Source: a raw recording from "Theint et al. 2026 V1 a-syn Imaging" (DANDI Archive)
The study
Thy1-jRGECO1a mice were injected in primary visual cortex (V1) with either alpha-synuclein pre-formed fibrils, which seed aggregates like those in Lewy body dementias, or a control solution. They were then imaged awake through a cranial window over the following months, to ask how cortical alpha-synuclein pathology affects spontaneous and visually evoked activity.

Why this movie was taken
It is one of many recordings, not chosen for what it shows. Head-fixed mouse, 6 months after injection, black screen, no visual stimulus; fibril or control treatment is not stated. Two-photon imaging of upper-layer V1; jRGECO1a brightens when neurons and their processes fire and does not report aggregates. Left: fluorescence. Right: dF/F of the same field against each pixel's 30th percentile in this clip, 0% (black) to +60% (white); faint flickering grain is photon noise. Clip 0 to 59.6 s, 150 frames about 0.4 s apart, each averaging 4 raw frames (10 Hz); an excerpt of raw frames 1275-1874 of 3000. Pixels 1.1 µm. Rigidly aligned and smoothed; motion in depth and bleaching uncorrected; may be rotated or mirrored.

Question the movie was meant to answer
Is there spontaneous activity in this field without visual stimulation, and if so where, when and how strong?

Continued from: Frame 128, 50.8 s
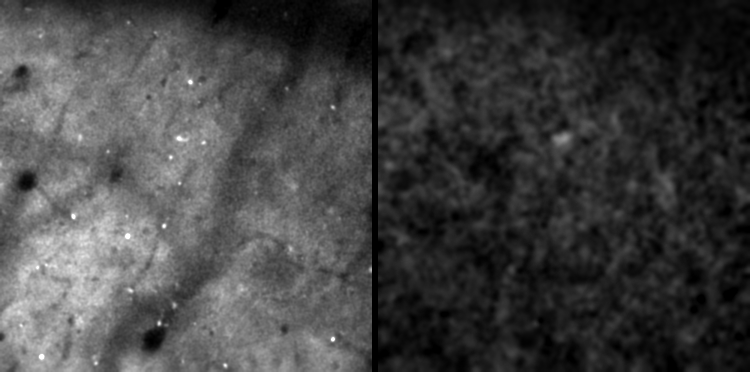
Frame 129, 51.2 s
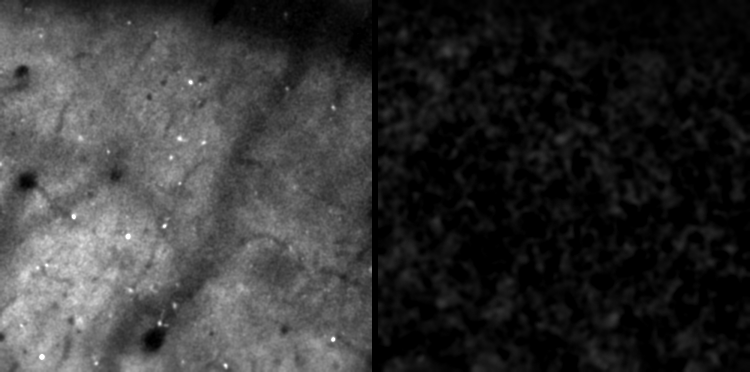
The neuropil drops back to near baseline across almost the whole field within 0.4 s, from about 8% to 1% above it, and no neuron or process stands out as active. A rise lasting a single frame followed by such a fall fits a brief shared activation, because jRGECO1a in Thy1 lines loses most of its signal within 0.4 s once calcium entry stops (PMC6181368). Fine capillary segments between the upper penetrating vessel and the pial-vessel shadow show no net gain in contrast, so a depth shift is possible but not supported. Hardly any tail remains, so the activation, if real, was short.

The punctum that looked elongated at 50.8 s is compact again, and its dF/F drops to a faint trace in the same step. This fits either a brief signal in a neighbouring process or a small sideways movement that has reversed, and cannot count as a spike burst. The patch beyond the shadow is also lost in the background, so it remains unconfirmed as a firing soma or co-active processes. This low frame does not show that the neurons are silent.

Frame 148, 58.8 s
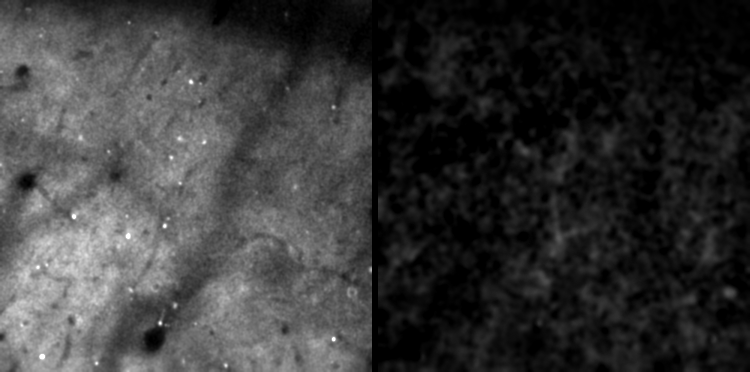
Sparse neuronal signals return after the deepest field-wide low so far. The neuropil sinks over three frames to about 8% below baseline at 52.0 s and is still 5% below at 52.4 s. It then recovers weakly, to 5% above baseline at 54.0 s, and by 56.4 s is stronger beyond the arched vessel. The fall is nearly uniform, including around the vessels, and vessel contrast stays steady, so reduced shared input to the neuropil is plausible.

At 55.2 s the edge neuron flashes again, about 25% above baseline and with its usual outline. At 56.4 s the ring neuron between the shadow and the arched vessel is raised by about 19%. It is quiet at 55.2 and 57.6 s, so it fired briefly.

By 58.8 s the neuron near the opposite border is the clearest active site, about 18% above baseline. Its ring was already discernible at 57.6 s with little dF/F, so a new calcium rise is more likely than refocusing. Slight sideways jitter of about 0.3 µm occurs between 56.4 and 58.8 s, too small to create a soma-sized event. A faint branched line along the shadow could be an active dendrite or a capillary margin.

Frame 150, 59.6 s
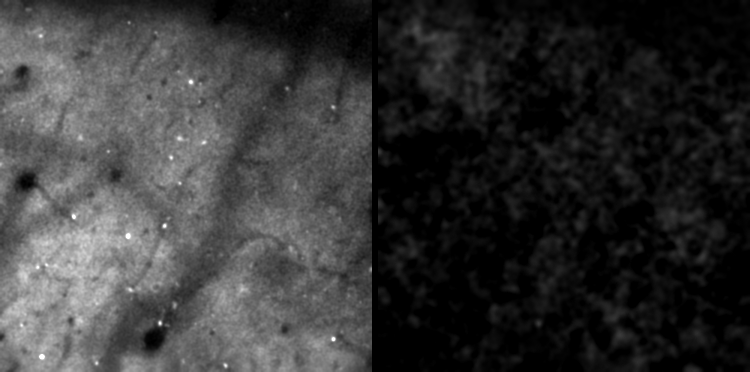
The last clear neuronal signal of the clip ends as the neuron near the opposite border loses its dF/F by 59.2 s. Its ring is still visible then, back at about its usual contrast, and is fainter at 59.6 s, so the cell has stayed in the focal plane and its calcium has simply cleared after a short burst. The branched line along the shadow fades in the same step; a brief dendritic signal or a capillary margin could both explain it.

A weak neuropil haze builds near the upper penetrating vessel by 59.2 s and persists, while most other processes sit near baseline. Local synaptic or dendritic activity could sustain it, but slight tilt is possible.

Across the clip, spontaneous activity is present but sparse: a few identifiable neurons and other small sites fire in turn, most bursts lasting 0.4–1.5 s, and the same cells fire repeatedly. The neuropil also rises and falls together by about 5–10%. Because vessel contrast does not follow these swings and the stable puncta follow them only weakly, real shared neuropil activity is more likely than focus or light-source changes, though without a movement or blood-flow record it remains unproven.

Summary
In this awake upper-layer V1, excitatory neurons fire without visual input, and calcium entry brightens jRGECO1a in their somata and in the dense neuropil of dendrites and axons. Activity was sparse and dominated by a few cells firing repeatedly and largely in turn. The most frequent was a ring-shaped neuron between the pial-vessel shadow and the arched vessel (3.6, 8.8, 12.0, 16.8, 25.6, 32.0, 34.8–35.6, 38.8–39.2, 47.2 and 56.4 s). Others were the neuron near the opposite border (18.0, 21.6–23.2, 32.8, 34.0 and 58.8 s), a cell cut by the field's edge (12.8, 46.0–47.2, 50.4 and 55.2 s), and a site between the upper penetrating vessel and the shadow (1.6, 23.2, 39.6 and 46.0 s). Most bursts lasted 0.4–1.5 s.

The neuropil also rose broadly by about 8–11% (17.6, 31.6, 44.4 and 50.8 s) and fell, often within 0.4 s. Such falls are within the reach of jRGECO1a in Thy1 lines, which halves in about 0.11–0.18 s (PMC6181368). The deepest low came at 52.0 s.

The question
Yes, local spontaneous activity is present. The best evidence is repeated brightening of the same soma-shaped rings, and the border neuron's bursts at 32.8 and 34.0 s while the field stayed steady. Active sites were scattered beside the pial-vessel shadow, near the opposite border and at the field's edge. Soma signals were mostly 20–40% above baseline. The strongest, about 50–55%, were the border neuron at 34.0 s, the ring neuron at 8.8 s and the edge neuron at 12.8 s.

Synchronous neuropil activity is probable but unproven. The swings are nearly uniform, vessel contrast does not change with them, and stable puncta follow them only weakly, which argues against focus or light-source changes. Small movements or blood-flow effects remain possible. Low frames do not show silence: the edge neuron was still raised at 47.6 s. One clip of unstated treatment cannot show an effect of fibrils.

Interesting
1. The same neurons reactivate, the ring neuron about ten times in a minute. A few excitable cells may dominate, or these cells may simply lie best in focus. That the same cells recur is highly certain; why is not. Volumetric imaging with cell tracking over the full recording would test this.

2. The border neuron's ring was discernible with little dF/F at 20.8, 26.0, 32.4, 47.6 and 57.6 s, whereas the other ring neuron was nearly invisible at rest. It could have high resting calcium, strong indicator expression or just good focus. The ring is certain, its cause is not. Lifetime imaging of a suitable calcium sensor, or a calcium-insensitive co-label, could separate these.

3. Neuropil rose and fell together across the field by up to about 10%, with the tissue around the large penetrating vessel rising less at 31.6 s but more at 44.4 s. In mouse V1, stimulus-independent neuropil signals can be coherent across the surface (PMC5519560), so shared arousal-related or recurrent input is plausible. Confidence is moderate. Pupil and running records with a static fluorophore and a plasma dye would separate neural drive from movement and blood flow.

